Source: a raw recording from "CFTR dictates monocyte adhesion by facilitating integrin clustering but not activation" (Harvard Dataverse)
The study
The authors examine how the chloride channel CFTR, mutated in cystic fibrosis, bears on monocyte adhesion through integrins. Monocytes were filmed in a flow chamber on three experiment days, with or without the chemokine CCL2 and with 0, 10 or 50 µM CFTR inhibitor.

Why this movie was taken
It is one field of the CCL2, no-inhibitor condition, recorded 2022-09-15; 'Rolling' names the assay, not what each cell does. The sheets label the run '5P10I10CCL2'; the paper describes a chamber coated with P-selectin and ICAM-1. The monocytes' source is not recorded (human blood in other folders). One panel, transmitted light with DIC-like relief; no fluorescence, so integrins cannot be seen. Dark bands at top and bottom appear to be channel walls. Flow is right to left (inferred). 512 x 512 px, about 0.97 µm per pixel (inferred). Every third raw frame is shown: 200 frames, 0.3 s apart, 0 to 59.7 s, so fast cells may be hard to follow. Fixed contrast, no registration. No addition during the movie is recorded; shear stress and time since perfusion began are unknown. It may be uneventful.

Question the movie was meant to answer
How do monocytes behave on this surface under flow with CCL2 and no CFTR inhibitor: which move, how, and which stay in place over the minute?

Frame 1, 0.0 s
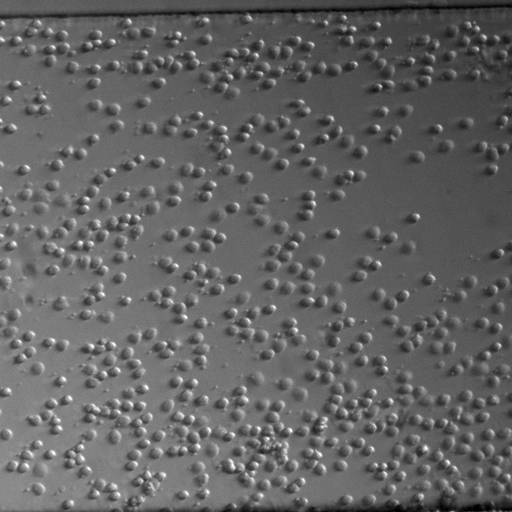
Monocytes carpet the floor of this flow chamber, which stands in for an inflamed vessel wall. In a vessel, PSGL-1 on the leukocyte's microvilli forms fast, short-lived bonds with P-selectin. Bonds break at the cell's rear as new ones form at its front, so flow makes the cell roll. CCL2, acting through CCR2 and G-protein signalling, can then switch LFA-1 and Mac-1 integrins to high-affinity states that hold ICAM-1 and stop the cell. The experiment asks how CFTR bears on that integrin step; this field, with CCL2 and CFTR uninhibited, shows the reference behaviour.

Hundreds of cells have already accumulated, so capture probably began well before this frame. Most are compact and nearly round, about 10–13 µm across, with little sign of the flattening and protrusions of crawling cells. Some look broader and softer-edged; they may be starting to spread, or may simply lie at another focal height. Many sit in short rows or clumps, perhaps because adherent cells help catch passing ones, though uneven settling would also do this. The small granules beside some cells could be platelets or cell fragments. One frame cannot separate rolling from arrest: integrins are unlabelled, so displacement over the coming seconds must distinguish them.

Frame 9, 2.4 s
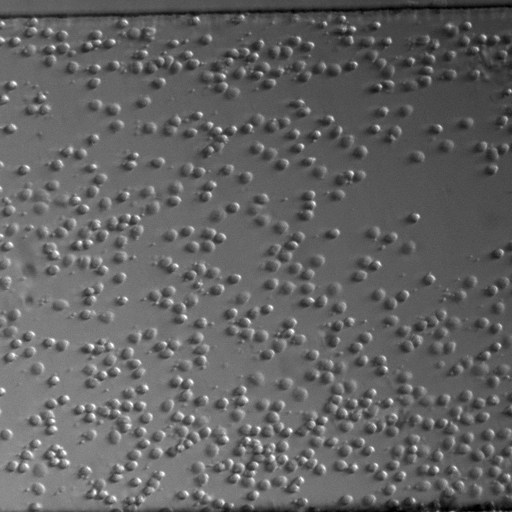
Two populations separate. Most monocytes hold their positions over 2.4 s, resisting the flow, while a minority moves downstream. Many movers are compact, sharply outlined cells that advance about 4–20 µm, or roughly 2–8 µm/s. Such slow travel along the surface fits P-selectin–PSGL-1 rolling, although rotation cannot be seen and the shear is unknown. Broader, softer-edged cells mostly stay put, which strengthens the idea that some are firmly attached and starting to spread. Compact shape alone does not mean rolling, however, as some bright, round cells also remain still.

Near the lower wall, one small cluster shifts downstream and changes its arrangement, and a denser one loosens into separate cells, so these groups are at least partly moving traffic rather than fixed aggregates. Some movers slip past or around stationary neighbours, which are probably obstacles and brief handholds. The stationary cells may be held by CCL2-activated integrins on ICAM-1, but 2.4 s cannot distinguish arrest from a pause.

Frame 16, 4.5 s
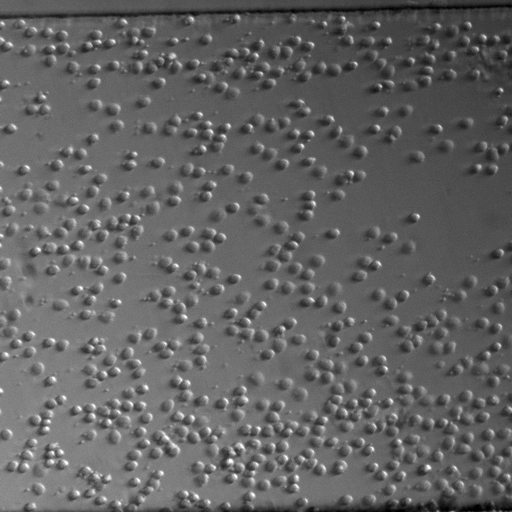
The slow traffic persists, and moving monocytes are now running up against stationary ones. Most cells have held position for 4.5 s, including isolated ones with no neighbour to lean on. Surface bonds must therefore be holding these lone cells, though this still cannot separate CCL2-driven integrin arrest from a long selectin pause.

Several trackable single movers advanced about 6–10 µm in 2.1 s, or roughly 3–5 µm/s. Rolling cells elsewhere often travel this way, as PSGL-1–P-selectin bonds break and re-form, but rotation is unresolved here.

In the lower half, one mover closes on a stationary neighbour, and loosely spaced cells gather into a tight rosette. Stationary cells probably act as obstacles, perhaps aided by brief cell–cell adhesion. Nearer the lower wall, a string of compact cells shifts downstream at roughly 10 µm/s and changes arrangement as it goes, whereas a small rosette farther downstream creeps only about 2 µm. Clumped cells thus differ widely in how strongly they are held.

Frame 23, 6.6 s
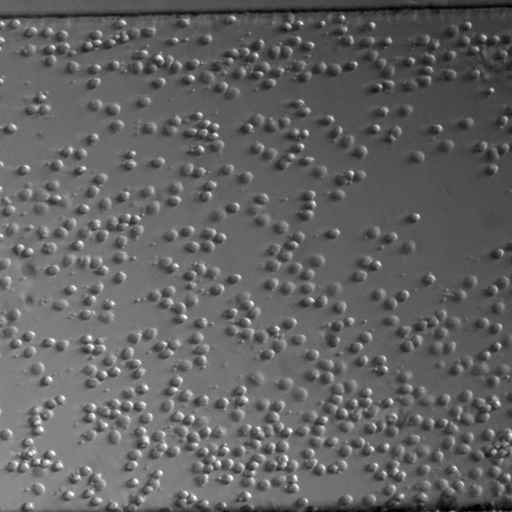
Adhesion under flow now looks intermittent: some monocytes pause, let go, travel quickly and are caught again. In the lower half, a cell beside a cluster barely shifts at first, then covers roughly 20 µm in about 0.6 s before stopping against a short string of cells downstream. That burst is far faster than the steady 3–5 µm/s of slower movers, so most of its surface bonds had probably failed, and contact with the string then stopped it. A brief hold therefore need not mean integrin arrest.

Clumps prove equally changeable. The tight rosette that gathered earlier opens into a square of four yet stays put, so it now seems anchored. Nearer the lower wall, the formerly creeping rosette slides downstream and merges with neighbours, while a new cluster arrives at the upstream edge.

Most cells, including isolated ones, still hold after 6.6 s. Their persistence increasingly favours firm adhesion, plausibly CCL2-activated integrin on ICAM-1, though unusually long selectin tethering remains possible.

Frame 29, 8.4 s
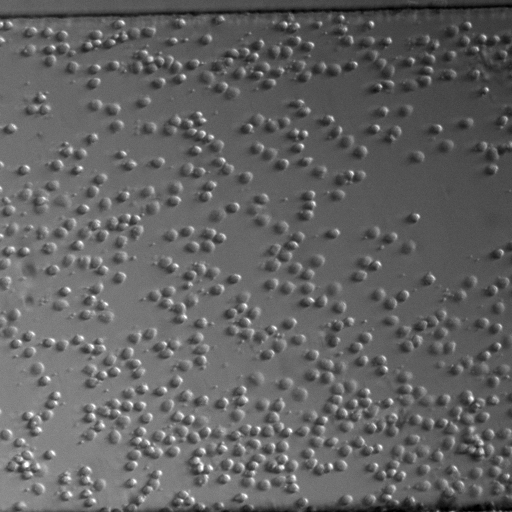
Cells in contact now release one at a time, which suggests that each monocyte's own bonds to the floor largely set how long it holds. The lower-half square of four, which I called anchored, is in fact breaking up: its leading upper member moved about 9 µm downstream in 1.8 s while the cells behind it shifted and stayed close together. Farther up the chamber, one of two side-by-side cells advanced a similar distance while its partner barely moved. At about 5 µm/s, both departures fit selectin-supported rolling better than complete detachment, though rotation remains unresolved.

Near the lower wall, by contrast, a dense, granule-bearing cluster travels roughly 25 µm as a group, about three times faster. Cell–cell adhesion, possibly through platelets, may hold it together, with few of its cells bonded to the floor and more of its bulk exposed to flow.

Most isolated cells still do not move, so the firmly held majority persists. Equal exposure to CCL2 evidently does not mean equal attachment; integrin activation, ligand density or contact time could differ between cells.

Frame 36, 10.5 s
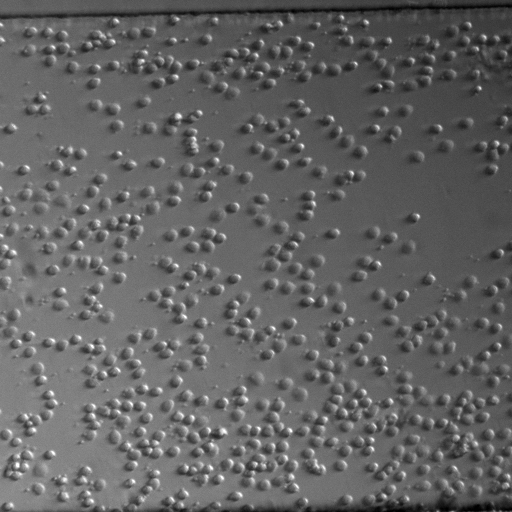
Stationary monocytes are now shaping the traffic by catching rolling ones. In the upper-middle chamber, loosely scattered compact cells close into a tight column across the flow; the farthest upstream member seems to cover about 15 µm, while those at the downstream side hardly move. The held cells probably supply the brake, and each arrival may gain extra contact time with the surface. Nothing yet shows that any newcomer has arrested.

Elsewhere, single compact cells still advance about 5–8 µm in 2.1 s, or 2.5–4 µm/s. In the midfield, a contacting pair slides on while the cell beside it stays, again pointing to differences in each cell's own floor bonds. Near the lower wall, a compact clump strings out as it travels, so its cell–cell contacts are loose.

Many isolated cells, including compact ones, have held for 10.5 s, time enough for a slow mover to travel 25–40 µm. Individual selectin bonds usually last seconds or less, so integrin-supported arrest is increasingly likely, though clusters of selectin bonds could also hold a cell.

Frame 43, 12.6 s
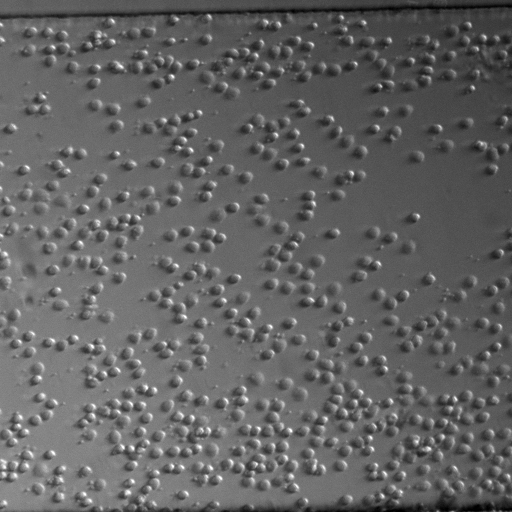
Catching is turning out to be temporary. The upper-middle column that I took as held cells braking new arrivals has come apart: several compact members slip about 10 µm downstream in 2.1 s, roughly 5 µm/s, and spread into a looser group. Contact slowed these cells without stopping them, as expected if selectin bonds resumed rolling before integrins engaged. A similar midfield column of three compact cells does not move, so what each cell has bonded to on the floor, more than its grouping, probably decides its fate.

Near the downstream edge, one cell leaves the end of a curved chain at about 4 µm/s while its two nearest neighbours stay, again showing independent release. Dense granule-bearing clusters in the lower chamber travel faster, about 18 µm in one case and perhaps 40 µm in another, consistent with more drag per floor bond.

Most isolated cells remain fixed, including a compact one beside the emptiest stretch of floor, still favouring firm adhesion there.

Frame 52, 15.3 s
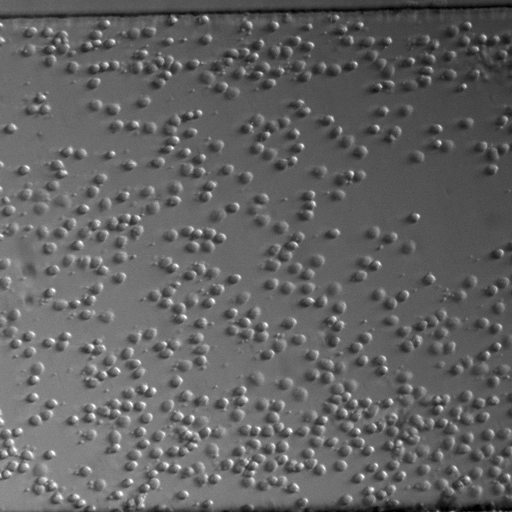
Monocytes are showing how easily a hold can fail: near the lower wall, a string of compact cells stays put for about 1.5 s, then slips some 20 µm downstream within 0.3 s, leaving its soft-edged neighbour behind. Its leading cells are gone 0.3 s later, while the rear one stops against a broad, fixed cell. At more than 60 µm/s, this is far too fast for the 3–5 µm/s rolling seen elsewhere, so the string's floor bonds probably failed almost together, perhaps because linked cells shared the drag; the link to the rear cell then gave way.

Single cells behave more gradually. In the lower half, one leaves a column and advances about 15 µm, slowing as it nears a broad, fixed cell. Central movers also close on stationary neighbours, and one covers about 10 µm before meeting its neighbour. Slowing before contact suggests re-formed surface bonds or disturbed flow near the obstacle, rather than collision alone.

The midfield column of three and the isolated cell by the empty floor remain fixed at 15.3 s. This further favours integrin-supported arrest, though without labels it stays an inference.

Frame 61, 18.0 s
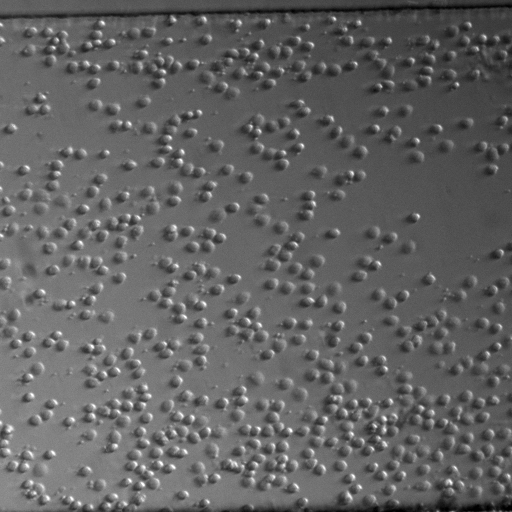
Surface bonds here seem to recapture monocytes, sometimes before they reach a neighbour. In the lower half, a compact cell parts from its partner with a jump of roughly 15 µm in about 0.3 s, then advances at only about 4–5 µm/s over open floor. P-selectin bonds have probably re-formed and returned it to rolling, since no cell blocked its path.

Higher up, near the empty floor, a compact cell leaves its broad, soft-edged partner and covers about 22 µm while the partner stays, again linking that shape with firmer attachment. In the upper-middle ring, another cell shifts sideways past a fixed neighbour, so the obstacle steers it without stopping it.

The dense granule-bearing cluster in the lower chamber travels at about 15 µm/s, then slows to roughly 6 µm/s among crowded cells. Collisions, extra contacts or slower local flow could all brake it.

The midfield trio and the isolated cell hold through 18 s.

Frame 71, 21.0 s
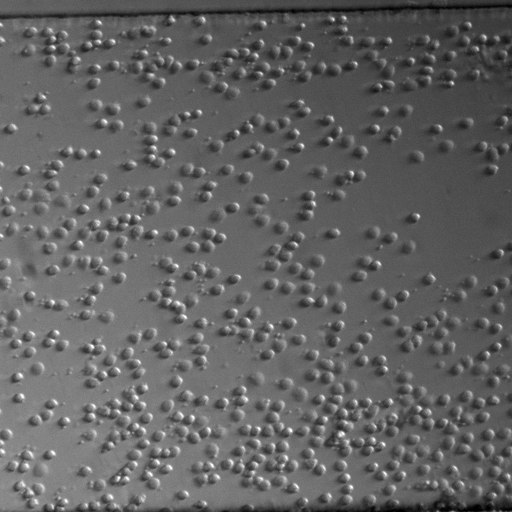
Soft-edged, firmly held monocytes act as a standing framework through which compact cells are passed from one temporary hold to the next. In the upper-middle chamber, several compact cells leave one loose column and restack about 14 µm downstream beside stationary cells, averaging about 5 µm/s. The nearby ring opens as compact members move away, while its broader members stay.

Lower down, a compact cell that overlapped a broad one has separated and lies roughly 19 µm beyond it, so contact delayed but did not capture it. In the lower-middle chamber, one of two neighbours closes on its partner, then slips past and apparently joins the granule-bearing group downstream. These contacts probably slow cells while selectin bonds form, without integrins necessarily locking.

The dense cluster near the lower wall covers about 35 µm, roughly 11 µm/s, and changes shape among crowded cells.

The midfield trio and the isolated cell remain fixed at 21 s, so compact cells too can be firmly held; shape is only a partial guide to arrest.

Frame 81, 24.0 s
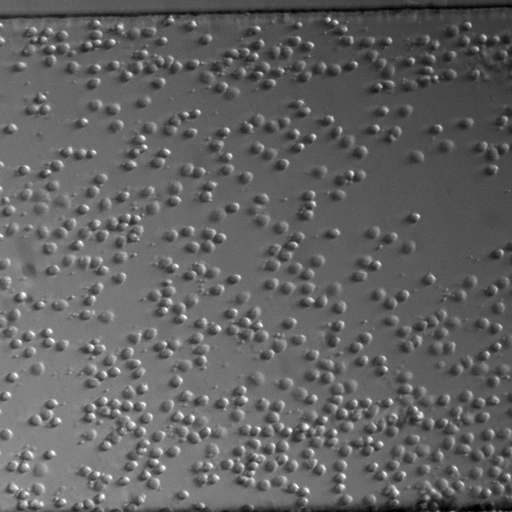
Compact monocytes keep cycling between capture and release, and the group that restacked in the upper-middle chamber has begun to leave again. Its middle members shear slowly about 10 µm downstream, averaging 3–4 µm/s, while the broad cell at one end and a cell at the other stay put. Stopping beside fixed cells for a second or so was evidently too brief, or the contact too weak, for these cells to lock; P-selectin bonds that keep breaking and re-forming would explain the gradual departure.

Nearby, two other compact cells leave broad, stationary partners, each covering about 18 µm at roughly 6 µm/s, again as rolling would predict. Lower down, a compact cell reaches a broad one from upstream and works around its edge to its downstream side without displacing it. The fixed cell deflects it but has not captured it so far.

The midfield trio and the isolated cell hold through 24 s, strengthening the case for integrin-supported arrest.

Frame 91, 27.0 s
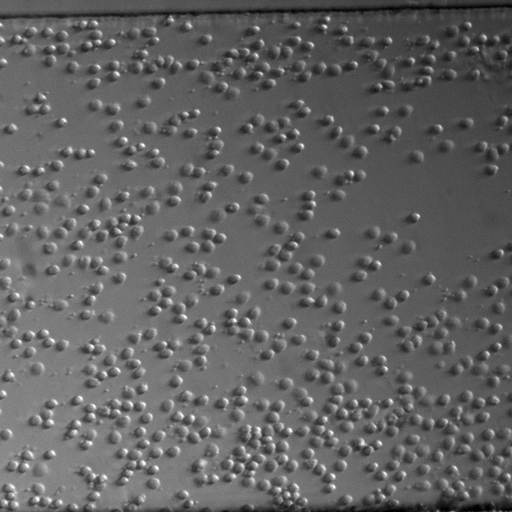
Held monocytes are now making traffic pile up. In the lower-middle chamber, a granule-bearing group arrives strung out along the flow. Its leading end stops beside cells that barely move while the rear keeps coming, so a row roughly 45 µm long folds into a tight rosette under 30 µm long within about 2 s. The floor bonds of the front cells probably carry the brake, with contact passing it back. As earlier groups showed, such jams can be temporary and need not mean integrin arrest.

Downstream, what appears to be another granule-bearing cluster covers about 30 µm in 0.9 s, then slows to only a few µm/s among neighbours, as if its surface bonds were re-forming.

Higher up, a lone compact cell crosses about 20 µm of open floor, averaging 7 µm/s. With no neighbour to slow it, selectin-supported rolling is the likeliest explanation.

The midfield trio and the isolated cell hold through 27 s.

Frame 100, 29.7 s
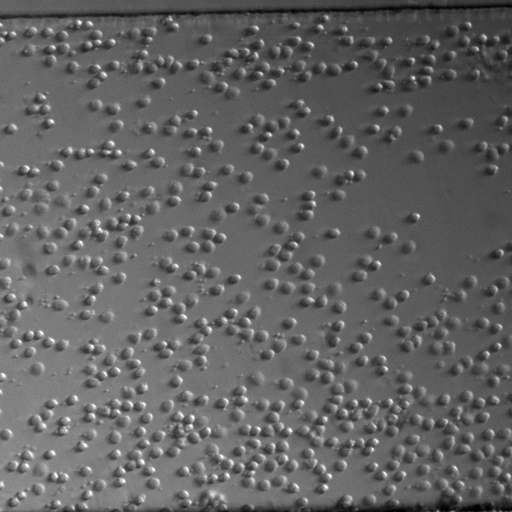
Jams can let go as abruptly as they form. In the lower-middle chamber, what appears to be the granule-bearing rosette that had just folded up breaks away as a group, covering about 45 µm in 0.9 s and leaving a few compact neighbours behind. At roughly 50 µm/s, most of its floor bonds must have failed almost together, with its cells still linked, possibly by platelets. It then slows to about 10 µm/s and loosens among resident cells, probably through contact with them and newly formed selectin bonds.

In the upper chamber, three compact cells advance 15–25 µm, or 6–9 µm/s, and draw up against the upstream end of a short row that barely moves. The row apparently stops or slows them, but earlier releases mean this is not yet arrest. Nearby, one compact cell leaves its broad partner and covers about 15 µm while the partner stays.

The midfield trio and the isolated cell have held through 29.7 s, half the movie, which makes a long selectin pause less likely than integrin-supported arrest.

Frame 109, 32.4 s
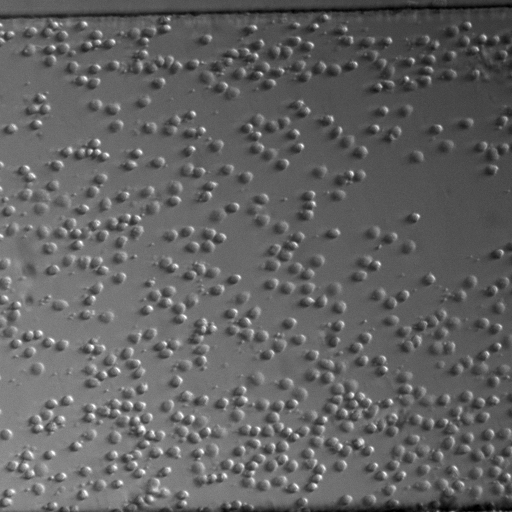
Monocytes in the same patch of floor now move at very different speeds, depending on how much floor contact holds them. In the lower chamber, a granule-bearing cluster travels roughly 35–40 µm downstream, averaging 13–15 µm/s, and ends strung out among fixed residents. Closer to the downstream edge, another granule-bearing group creeps only about 6 µm toward held cells. Granules alone therefore do not mark fast cargo; the slow group probably has more cells still bonded to P-selectin.

In the lower-middle chamber, loosely strung compact cells close into a tight rosette by about 31.2 s and keep that arrangement to 32.4 s, though earlier rosettes broke up.

Higher up, a compact cell appears to slip past a broad one and emerge downstream, about 20 µm on, while the broad cell stays. Beside the short row, compact arrivals press closer but still slide about 12 µm, nearly 5 µm/s: braked rather than arrested, as in selectin rolling.

The midfield trio and the isolated cell hold through 32.4 s.

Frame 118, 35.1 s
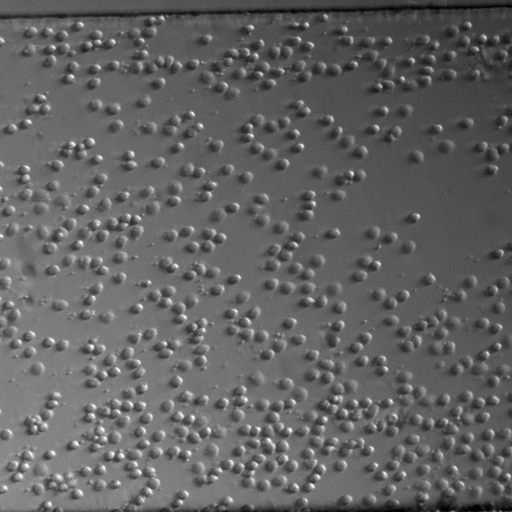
Compact single monocytes keep rolling at similar speeds in separate parts of the chamber. One near the upper wall leaves a partner that stays, another passes a soft-edged neighbour, and one in the lower half reaches open floor; each covers about 11–13 µm, or 4–5 µm/s. In other work, PSGL-1–P-selectin bonds turn over in a way that steadies rolling speed, which could explain this agreement, though I have picked trackable cells.

Linked cells remain jerkier. In the lower chamber, a granule-bearing cluster lingers among residents for about 1 s, jumps roughly 25 µm in 0.6 s, then nearly stalls beside other cells. Many shared floor bonds probably failed together before contact and new bonds braked it. Farther downstream, a loose ring folds into a tight rosette while a trailing compact cell closes in.

The lower-middle rosette that had kept its shape opens into a column after about 33.6 s, shifting only a few µm. The midfield trio and the isolated cell hold through 35.1 s.

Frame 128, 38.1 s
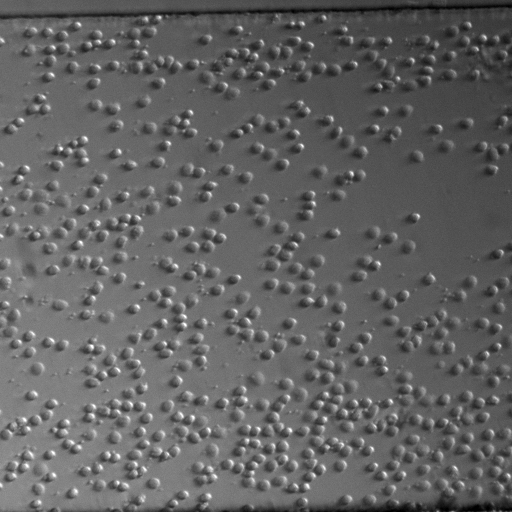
Linked monocytes are being pulled apart when some members release before others. In the lower chamber, a granule-bearing cluster advances about 20 µm in 2.1 s, nearly stalls around 37.2–37.5 s, then separates into smaller groups by 38.1 s. Flow probably drags its less firmly bonded members free, so the links between cells are weaker than the total load.

Farther downstream, the leading rosette creeps on at about 5 µm/s while much of its trailing chain lags. One compact cell breaks from that chain, jumps roughly 13 µm within 0.6 s, then slows to only a few µm/s over open floor. No neighbour stops it, so renewed P-selectin bonds are again the likely brake.

The lower-middle column sheds compact cells that slide about 15 µm and stack against residents by about 36.6 s; one then appears to slip past. Higher up, single cells still advance at 4–6 µm/s, one leaving a fixed partner. The midfield trio and isolated cell hold through 38.1 s.

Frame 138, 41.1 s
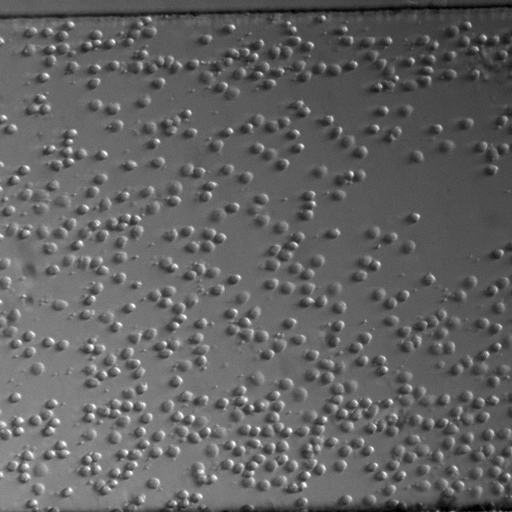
Most moving monocytes are still rolling slowly, but one failure shows how far a cell can travel between surface holds. In the lower half, a compact cell stays near its neighbours until 39.9 s, then by 40.2 s lies about 35 µm downstream, smeared by its speed. It then slows to only a few µm/s beside a broad, fixed cell. At more than 100 µm/s, its floor bonds had probably all failed together; new P-selectin bonds, neighbour contact, or both then recaptured it.

Elsewhere, lone compact cells cover roughly 10–15 µm in 3 s, or 3–5 µm/s, at a steadiness that fits rolling. In the upper chamber, several advance 13–15 µm past a broad cell that stays put and draw into a column across the flow. Near the lower wall, a pair slides about 18 µm and completes a square of four beside two held cells, but earlier squares broke up.

The midfield trio and isolated cell hold through 41.1 s.

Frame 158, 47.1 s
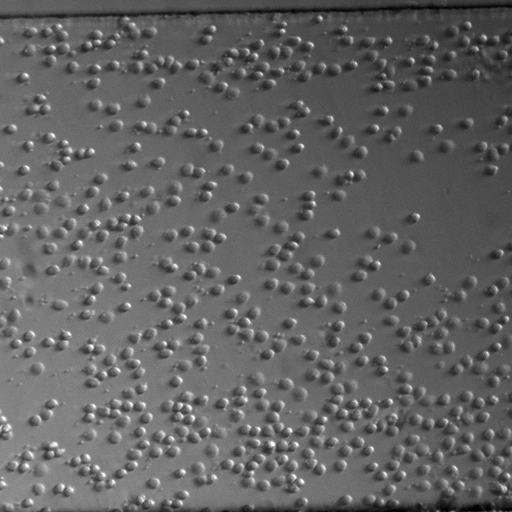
Fewer monocytes are now on the move: those travelling faster than 1 µm/s fall from about 40 at a time to about 25 by 44 s, while their usual pace changes little. A large fall in flow should have slowed the rest, so movers are probably leaving or stopping faster than new ones replace them. Where neighbours barely interfere, single cells still roll at similar speeds: in the upper half, several each advance 18–24 µm in 6 s, 3–4 µm/s, as expected if P-selectin bonds set the pace. One reaches a fixed group and sits against its upstream member, though whether it has arrested is unknown.

In the lower half, a compact cell slips past a broad, fixed one at about 15 µm/s, nearly stalls beside a resident group around 44–45 s, then speeds up and joins a held pair about 50 µm from its start. Its hold was probably transient selectin or cell–cell bonding.

Near the lower wall, compact cells join a line behind held cells, then most leave between 46.2 and 47.1 s, while three residents stay. The new square of four also opened into a staggered chain. The midfield trio and isolated cell hold through 47.1 s, still favouring integrin-supported arrest.

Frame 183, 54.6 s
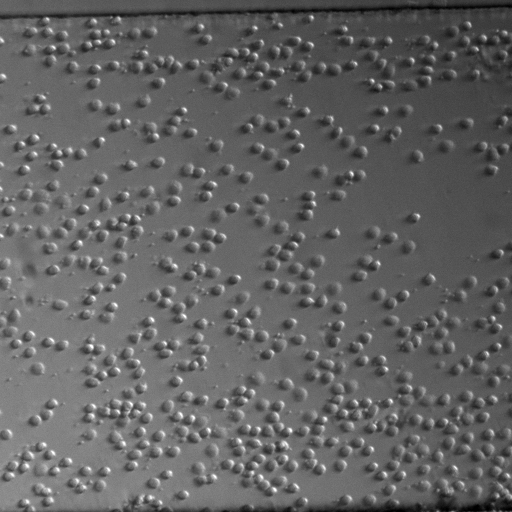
Monocytes again pass through pause, sudden failure and recapture. In the lower chamber, a tight rosette of compact cells barely moves until about 48.3 s and is blurred by its own motion at 49.5 s. It covers about 30 µm by 51.0 s, then slows against a resident row and creeps only a few µm more by 54.6 s. Its floor bonds probably failed together, and contact with held cells plus new selectin bonds then braked it.

Single cells do not share that moment. Two in the lower half creep at only about 2 µm/s throughout, each closing on a stationary neighbour, so they probably kept rolling bonds, and others near the lower wall set off between about 50 and 52.5 s. Traffic across the field is, if anything, slow when the rosette lets go, so a brief rise in flow is unlikely and separate bond failures fit better.

In the upper chamber, lone compact cells still cover roughly 16–35 µm, or 2–5 µm/s. The midfield trio and isolated cell hold through 54.6 s, further favouring integrin-supported arrest.

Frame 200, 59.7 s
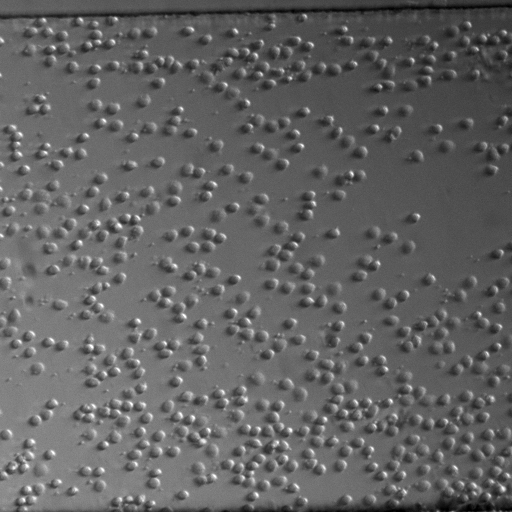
Monocytes end the minute in two persistent states, held or rolling, with linked cells alternating between slip and brake. In the lower chamber, a granule-bearing cluster is blurred by its motion at 55.5 s and covers about 25 µm by 57.0 s. It then slows to roughly 5 µm/s and packs around residents, most of which stay put. New P-selectin bonds and neighbour contact probably brake it, but nothing shows that integrins have locked.

In the upper half, compact single cells advance about 12–19 µm in 5.1 s, or 2.5–4 µm/s, still consistent with rolling. One slips past a broad, fixed cell, and several draw into a column near the downstream edge. Lower down, another leaves its soft-edged partner only after about 57 s, later than the cluster, so its release was probably its own.

The midfield trio and isolated cell have held for 59.7 s. Integrin-supported arrest best fits such stability, but this field alone cannot show that CCL2 caused it or how CFTR contributes.

